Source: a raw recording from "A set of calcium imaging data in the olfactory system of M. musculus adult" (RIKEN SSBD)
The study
In vivo two-photon GCaMP imaging of the adult mouse olfactory system, from sensory neurons to mitral/tufted cells. It compares activity during nasal airflow (natural breathing, artificial sniffing or continuous flow) and during odors at several dilutions.

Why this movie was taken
It is one trial of a concentration series with octylamine, 'Pna' (probably phenethylamine) and a blank. This trial is octylamine 1:8100 (name and dilution inferred from the file label) in a living, tracheotomized mouse, with artificial sniffing at one cycle per 0.6 s (inferred). GCaMP3 (brighter when calcium rises) is in mitral/tufted cells; the signal is thought to come from their dendrites in glomeruli (inferred). Both panels show the same 509 x 24 µm strip, 0.66 µm per pixel. Top: fluorescence, gray. Bottom: dF/F against the mean of 48-53 s; black no change, red +30%, yellow +80%, white +150% or more, blue -25%, cyan -50%. The 207 frames, 0.106 s apart, each average 3 scans and cover 48.0-69.8 s of a 73 s recording. Stimulus times are not recorded; odor onset at about 55 s is inferred from other trials, and offset is unknown. No motion or bleaching correction; detector offset is not subtracted. The movie may be uneventful.

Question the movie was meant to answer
Does fluorescence in the strip change around the inferred odor time at this dilution, and if so where, when and in which direction?

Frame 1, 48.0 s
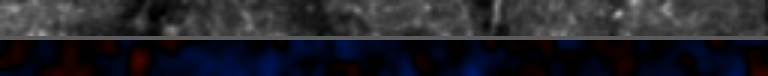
Mitral and tufted cells, the olfactory bulb's output neurons, probably fill this strip with their dendritic tufts. In the mouse bulb, sensory axons carrying the same odorant receptor converge on a glomerulus and release glutamate onto these tufts, while periglomerular and other local interneurons inhibit them. GCaMP3 reports the resulting dendritic calcium: excitation should raise it, and inhibition can lower it if the cells are already active. Tracheotomy separates breathing from nasal airflow, so the artificial sniff, about every 0.6 s, sets when air reaches the nose. Airflow alone can drive some sensory neurons, so this baseline is not necessarily silent. The trial asks whether dilute octylamine pushes any glomerulus above or below that ongoing activity.

Now, about 7 s before the inferred odor onset, the cells look close to rest. Mottled neuropil forms broad patches, probably parts of several glomeruli, and the dark gaps between them may be vessels or tissue with little indicator. Calcium sits slightly below the baseline mean along much of the strip, with small, weak rises scattered among the dips. No whole patch is clearly active. A sniff trough could produce the slight overall dip, but one frame cannot separate that from noise or small tissue movement.

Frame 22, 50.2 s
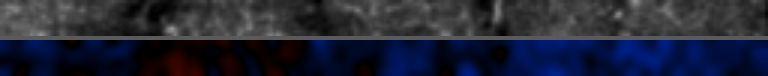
The mitral and tufted cell dendrites are swinging around baseline in a regular rhythm, well before the inferred odor onset, and no patch holds a rise or a fall. Calcium rises and falls by only about 3-10%, once every 0.6 s, which matches the inferred artificial sniff. Neighbouring stretches, roughly 75-100 µm wide, move as blocks and are staggered: the right-end tufts peak first (49.3 and 49.9 s), the mid-strip tufts follow almost at once, and the patch beside the left-hand dark gap peaks later (49.5 and 50.1 s). By 50.2 s most of the strip has dipped while that late patch is still slightly high. That width fits a mouse glomerulus, whose tufts share sensory input and local inhibition, so the blocks are probably glomeruli driven by airflow at different sniff phases.

The tissue stays in place to within about a tenth of a micrometre from frame to frame, too little sideways movement to change patches this broad, although a small shift in depth is not excluded. Any odor response must outlast or exceed these swings.

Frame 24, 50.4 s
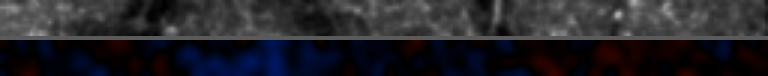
The mitral and tufted cell dendrites are still swinging around baseline, and over 0.2 s two regions swap sign. The patch beside the left-hand dark gap, just past its peak at 50.2 s, falls through the mean to about 4% low. The right-end tufts climb from about 8% low to slightly above the mean, and those just beyond the thin bright process rise with them. The mid-strip tufts between recover only to the mean. These swings are weak, and none is held.

The same exchange recurs about every 0.6 s, so a staggered, sniff-driven rhythm explains it well: 0.2 s is a third of that cycle, and glomeruli can follow airflow at different phases. The speed is no objection, because the fluorescence needs to change by only a few percent of its resting level. Odor is not expected for more than 4 s.

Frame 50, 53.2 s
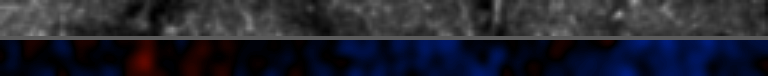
The mitral and tufted cell dendrites keep cycling around baseline every 0.6 s, now with slightly larger swings in the mid-strip. The mid-strip and right-end tufts, about 200 µm apart, rise together near 51.2, 51.8 and 52.3 s and fall below the mean between these peaks; the mid-strip reaches about 12% at 52.3 s. The patch beside the left-hand dark gap runs later, peaking near 51.3, 51.9 and 52.5 s, so it is below the mean at 52.2 s while the others climb. The tufts just beyond the bright process swing less regularly and sit low from about 51.6 to 52.2 s.

Patch edges roughly match the dark gap and the process, and the texture stays in place, which fits separate glomeruli receiving airflow-driven input at their own sniff phases. The brief rise inside the left gap is doubtful, because little resting fluorescence there inflates dF/F. None of this is attributable to odor yet.

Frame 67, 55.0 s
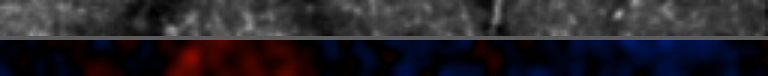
The mitral and tufted cell dendrites alternate in two staggered groups, which fits calcium following the artificial sniff. Tufts from the middle of the strip to the right end are high at 53.5, 54.1 and 54.7 s and at or below the mean around 53.8, 54.4 and 55.0 s; those left of the dark gap mostly follow. The patch just right of that gap, about 100 µm wide, is low at 53.5 and 54.7 s and high at 54.3 and 55.0 s.

The patch is not exactly opposed: it peaks about 0.15-0.2 s after the others, a quarter to a third of the 0.6 s cycle, and the right-end tufts lead slightly. It is probably one glomerulus receiving airflow-driven input, or local inhibition, at a later sniff phase. In other mouse work, nasal airflow sustains part of the resting activity of glomeruli (PMC13116878). Such a fixed stagger between neighbours is hard to explain by the whole tissue moving together.

The 55.0 s rise largely repeats the one at 54.3 s, so it is not yet an odor response.

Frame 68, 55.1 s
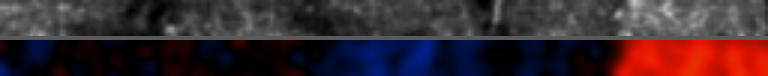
The mitral and tufted cell dendrites nearest the right end have switched on abruptly: within one frame, about 0.1 s, their GCaMP3 signal goes from slightly below baseline to roughly 30% above it. This far exceeds any earlier swing. It fills a patch about 100 µm wide with a sharp inner edge, while the tufts just beyond stay near the mean. The patch brightens in place with its texture preserved, so calcium entry explains it better than movement.

One glomerulus is probably receiving synchronous glutamate release from its sensory axons. The timing fits the inferred odor onset, so octylamine is the likely drive, although one frame cannot exclude an unusually strong sniff response.

The mid-strip dip is no deeper than earlier ones and is not evidence of odor-evoked inhibition. The patch beside the left gap loses its small 55.0 s rise on schedule, as in each earlier sniff cycle.

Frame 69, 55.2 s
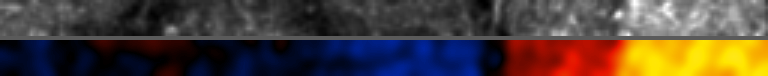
The excitation is growing and has recruited a second group of mitral and tufted cell dendrites. At the right end, GCaMP3 roughly doubles its rise to about 70-80% in 0.1 s, so calcium is still entering those tufts. The neighbouring tufts, about 75 µm wide and reaching back to the bright process, jump from near the mean to roughly 20-30% above it. They are probably a second glomerulus with weaker or later octylamine input. Scattered light from the first is a poor explanation, because its strong rise at 55.1 s barely lifted this neighbour. Local excitation between glomeruli is possible but not shown.

Both patches brighten with sharp limits and much of their texture retained, which makes movement or an ordinary sniff swing less likely than at 55.1 s. Across the process, the mid-strip tufts stay about 10% low, over a slightly wider stretch. Lateral inhibition could contribute, but this dip still lies within their earlier swings.

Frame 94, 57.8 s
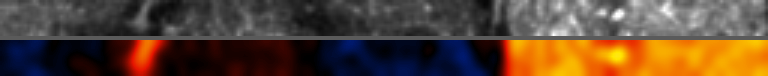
The two right-hand glomeruli are strongly excited and follow the artificial sniff almost from the start. GCaMP3 at the right end peaks near 125% around 55.8 s, then swings every 0.6 s: troughs fall from about 80% at 56.2 s to 57% at 57.3 s, and peaks from about 115% to 93%. Its neighbour passes 50% by 55.4 s and reaches about 77% at 55.9 s; its later peaks hold near 70-77%, above troughs of 35-42%. Sensory adaptation or growing inhibition thus weakens one glomerulus while the other is sustained. Such confined excitation makes octylamine the probable cause.

The patch right of the left gap gives a third, brief response: sniff-timed rises of 17-18% at 55.5 and 56.2 s, more than double its earlier swings, fade by about 57.3 s.

The mid-strip tufts sink to about 15% below baseline and cycle between there and 4-9% low. Inhibition would fit, but they fall about 9% over these seconds in the no-odor trial too, so octylamine is not the only cause. In the left gap, the upper end of an oblique process brightens from about 55.5 s and the rest from 57.4 s.

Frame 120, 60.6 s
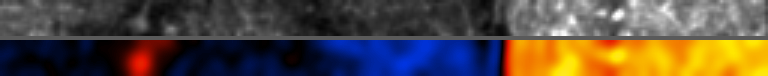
The two right-hand glomeruli keep answering each artificial sniff, but only one is weakening clearly. At the right end, GCaMP3 peaks decline over five cycles from about 83% above baseline at 58.2 s to 68-69% by 60.6 s, and troughs from about 45% to 28%. The neighbour's peaks stay near 65-72% above troughs of 33-37%, so its drive is almost steady. Adaptation specific to one receptor's sensory axons, or stronger local inhibition of its glomerulus, would separate them; in other mouse work, loss of response during a long odor arises mainly in the sensory neurons (PMC4585128).

The mid-strip tufts remain suppressed, cycling between about 8-10% and 15% below baseline. Their sniff swings have shrunk to roughly half, which fits a real loss of activity better than focal drift.

In the left gap, the oblique process and its rounded end, perhaps a small cell body, peak near 80-85% at 58.8-59.2 s and fade to about 30% by 60.6 s. No clear 0.6 s rhythm rides on them, so a slower calcium transient in one cell is likely.

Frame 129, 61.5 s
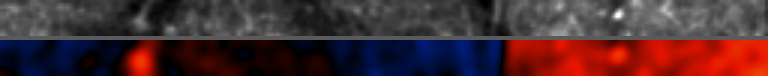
The two right-hand glomeruli are following the artificial sniff while their octylamine response weakens. At the right end GCaMP3 is near 69% above baseline at 60.6 s, 25% at 61.0 s, 62% at 61.2 s and 26% at 61.5 s. The neighbour, steady until now, drops from a 66% peak at 60.7 s to 53% at 61.2 s, then to 22%. The cycle of about 0.6 s persists, so drive is failing within the sniff rhythm, as adaptation, growing inhibition or odor clearance would produce.

The patch right of the left gap turns slightly positive at 60.9 and 61.5 s, near the excited glomeruli's troughs, keeping its later pre-odor phase.

The mid-strip tufts climb from about 15% below baseline at 61.1 s to the mean at 61.3 s, higher than any sniff peak of the previous six seconds, then dip to about 6% low. Their suppression is therefore probably ending. The oblique process fades to its lowest at 61.1 s and begins to brighten again.

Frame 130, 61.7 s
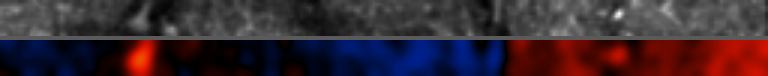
The two right-hand glomeruli are losing their octylamine response. Over about 0.2 s GCaMP3 falls from roughly 33-38% to 10-15% above baseline in most of both, while the outermost tufts at the right end keep about 24%. The recent peaks, about 0.6 s apart, predicted a rebound near 61.8 s, so a further fall here suggests that sniff-driven input is failing, probably as odor clears or adaptation deepens. A late or smaller rebound could still follow. The inner part of the right-end glomerulus drops more than its outer part, perhaps because its tufts receive uneven input.

The mid-strip tufts are about 9% low, a trough shallower than the 12-16% dips during the strong excitation, so they seem to be returning to ordinary sniff swings. Release from inhibition as the excited glomeruli quieten would fit, as would a change in airflow. The patch right of the left gap slips back to the mean. The oblique process keeps brightening, now past 40% at its brightest.

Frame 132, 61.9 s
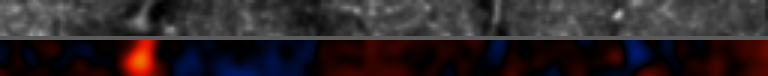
The two right-hand glomeruli have now lost nearly all of their octylamine response. GCaMP3 in their mitral and tufted tufts falls from roughly 12-15% above baseline to 5-7% at 61.8 s and near the mean by 61.9 s. The sniff rebound expected around 61.8 s does not appear, so sensory drive has probably failed, through odor clearance or adaptation. A later return is still possible.

The mid-strip tufts rise from about 9% below baseline to 4% above it. Their previous peak was at 61.3 s, about one sniff earlier, and the patch right of the left gap dips as they rise, so the staggered pre-odor rhythm has returned there. Curved neuropil structures become clearer as the mid-strip brightens, as active tufts filling with calcium would, although a small focal shift could add to it. The suppression thus lifts as the excited glomeruli fall silent, which fits inhibition tied to the stimulus but could also follow a change in airflow.

The oblique process brightens further, with its own time course.

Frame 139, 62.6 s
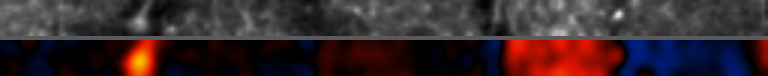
The two right-hand glomeruli have uncoupled: one stays below baseline while its neighbour switches back on. The right-end tufts sink to about 11% low at 62.2 s and recover only partly by 62.6 s. This could be inhibition after strong excitation or reduced airflow-driven activity. The neighbour hovers just above the mean until 62.4 s, then GCaMP3 climbs to about 14% and 23% in two frames, filling the same 75-80 µm as its earlier response. Their opposite behaviour supports two separate glomeruli. Residual octylamine or an odor-off rebound could drive this rise.

The outermost edge stays positive beside the suppressed tufts, over less than 10 µm before the image ends. It may be the rim of another glomerulus or a single process, too little of it to tell.

The mid-strip tufts peak near 62.0 s, dip by 62.2-62.4 s and recover, so their sustained suppression has given way to ordinary sniff swings. The oblique process continues to brighten, to about 70% at its brightest, a second rise distinct from the one before 61 s.

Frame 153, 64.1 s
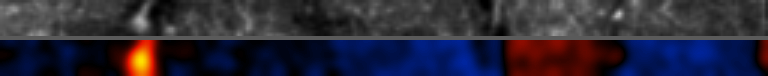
The glomerulus beside the bright process holds a second, weaker response, paced by the sniff and fading. GCaMP3 in its tufts peaks near 28% above baseline at 62.7 s, 25% at 63.3 s and 16% at 63.9 s, with troughs of 14 and 10% between, and is about 10% at 64.1 s. The peaks stay about 0.6 s apart but come roughly 0.2 s later in the cycle than before: they formerly coincided with the mid-strip peaks and now coincide with those of the late patch right of the left gap. Simple residual octylamine acting as before would not obviously shift the phase, so a change in drive, such as an odor-off rebound or release from inhibition, is plausible.

The right-end tufts cycle between about 10-12% low and the mean, so they follow the sniff from a lowered level. Mid-strip tufts alternate between slightly above the mean and about 10% low.

The oblique process levels off near 80% at its brightest without following these swings, which fits a separate cell's prolonged calcium elevation.

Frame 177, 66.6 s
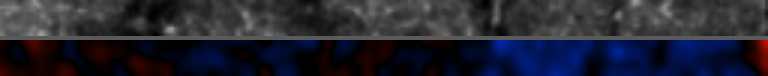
The glomerulus beside the bright process ends its second response and loses its rhythm. GCaMP3 in its tufts makes one more sniff-timed peak, about 14% above baseline at 64.5 s, falls to the mean by 64.9 s and then settles 5-11% low. From about 65 s its sniff swings shrink to roughly 1%, a quarter or less of their pre-odor size, so its airflow-driven activity has largely stopped. The right-end tufts are low too, deepest near 15% at 65.8 s, but still cycle every 0.6 s, as do tufts farther left. Uniform bleaching or whole-tissue drift would not silence one glomerulus between rhythmic neighbours; lingering inhibition or failed sensory drive is more plausible. The outermost edge stays positive.

The oblique process and its rounded end fade smoothly from about 80% to nearly baseline over 2.5 s, the thin process slightly ahead. Nearby structures keep their sharpness during this steady decline, which favours calcium clearance in one cell. The dim resting signal there exaggerates the percentages.

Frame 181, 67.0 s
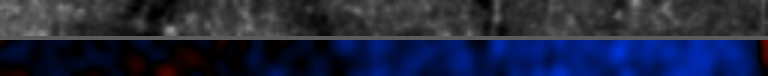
The two formerly excited glomeruli stay below baseline but behave differently within a sniff. The right-end tufts swing from about 6% low at 66.6 s to 14% low by 66.9-67.0 s, an ordinary sniff trough on top of a persistent depression. The tufts beside the bright process merely drift from about 8 to 12% low, with hardly any rhythm. Lingering inhibition could silence that glomerulus, as could sensory axons that no longer answer the airflow.

The other tufts keep the staggered rhythm. The mid-strip tufts rise slightly above the mean at 66.7 s, then fall to about 5-8% low by 66.9-67.0 s. The patch right of the left gap peaks at 66.8-66.9 s as they fall, then returns toward the mean. Airflow is therefore probably still reaching the nose in the usual cycle.

The dip momentarily spans the bright process only because the mid-strip is in its sniff trough, so it is no sign of shared drift. The outermost edge stays positive, arguing against uniform dimming.

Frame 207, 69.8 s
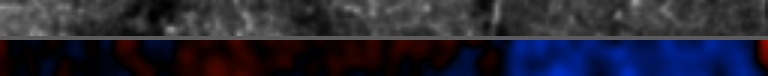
The two formerly excited glomeruli stay depressed to the end, while mitral and tufted tufts elsewhere keep following the sniff. GCaMP3 beside the bright process lies flat at about 10-14% low, with almost no 0.6 s rhythm. The right-end tufts still cycle, between about 6 and 15% low, and never regain the mean. The mid-strip tufts swing from about 8% low to peaks of 10% at 67.9 s and 14% at 68.5 s, as large as before odor, so their odor-period suppression has not persisted.

The patch right of the left gap keeps its late phase, low as the mid-strip peaks.

The depression stops sharply at the process, with a rhythmic glomerulus on one side and an almost silent one on the other. That is difficult for drift or bleaching and fits lingering inhibition or adapted airflow-driven input, although the silent tufts have also lost some of their texture, so a small local focal change remains possible. Overall, dilute octylamine probably excited two neighbouring glomeruli from 55.1 s, followed by a below-baseline phase; the cause of the mid-strip suppression remains uncertain.

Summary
In the olfactory bulb, sensory axons sharing a receptor excite mitral and tufted cell dendrites within a glomerulus, while local interneurons restrain them. From 48 to 55.0 s, GCaMP3 in these dendrites cycled weakly around baseline every 0.6 s, with a fixed stagger between patches, probably through airflow-driven input at each artificial sniff. At 55.1 s the glomerulus nearest the right end switched on, and its neighbour beside the bright process followed by 55.2 s. They peaked near 125% and 77% above baseline and followed every sniff. The end glomerulus weakened steadily, its peaks halving by 61.2 s, while its neighbour stayed almost steady until about 60.7 s. The patch right of the left gap answered only the first few sniffs. Both strong responses collapsed after 61.2 s and were near the mean by 61.9 s. The neighbour responded again, up to 28%, from about 62.5 to 64.6 s, later in the sniff cycle than before, then went below baseline and nearly lost its rhythm. The end glomerulus stayed mostly low but rhythmic. Mid-strip tufts were low from about 55.1 to 61.3 s.

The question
Yes for the rises. Fluorescence rises in two adjacent glomeruli, together roughly 175 µm wide, within 0.1-0.2 s of 55.1 s, far beyond every pre-odor swing, and lasts until about 61.8 s; 55.0, 55.1, 55.2 and 60.6 s show this best. A third patch, about 100 µm wide, rises by up to 18% at 55.5-57 s. The same two glomeruli respond strongly in the octylamine 1:300 and 1:900 trials, while in the no-odor trial the end one scarcely changes and the neighbour rises only about 10% on average, so octylamine is the probable cause. Fluorescence falls in the mid-strip by about 10-12% on average (60.6 s). That fall is only partly attributable to octylamine: the no-odor trial shows about 9%, the stronger octylamine trials about 14-20%. A change in airflow or trace odor at the valve switch could explain the shared part. Both excited glomeruli also end low (69.8 s). Stimulus times are not recorded, but the mid-strip recovers near 61.4 s in both this and the no-odor trial, so the stimulus probably ended about then.

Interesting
1. The neighbour's second response (62.6 s), while the end glomerulus is below baseline, peaks about 0.2 s later in the sniff cycle than its resting rhythm. This could be an odor-off rebound, release from inhibition or residual octylamine. I am confident that the two uncoupled and that the phase shifted, but not of the cause. Repeated trials with recorded valve times and varied odor durations would test this, with sensory axon imaging to separate input from local circuitry.

2. The neighbour ends about 12% low and almost without rhythm, between glomeruli that still follow the sniff. This could be lingering inhibition or adapted airflow-driven input; I am fairly confident it is neither uniform bleaching nor whole-tissue movement. The no-odor trial lacks it. Stop the airflow, block GABA receptors locally and add a calcium-insensitive reference label.

3. The oblique process and rounded end in the left gap brighten twice, peaking near 59 and 63.5 s with a trough at 61.1 s, without a clear sniff rhythm. Two peaks also appear in the octylamine 1:900 and 'Pna' 1:900 trials, a single long rise at octylamine 1:300, and nothing in the no-odor trial. This is probably one cell's odor-linked calcium, perhaps with separate on and off components; juxtaglomerular neurons elsewhere in the mouse bulb include odor-off cells (PMC3578271). My confidence is moderate, because low resting signal inflates the change. Volumetric imaging with a structural label, and varied odor durations, would decide.

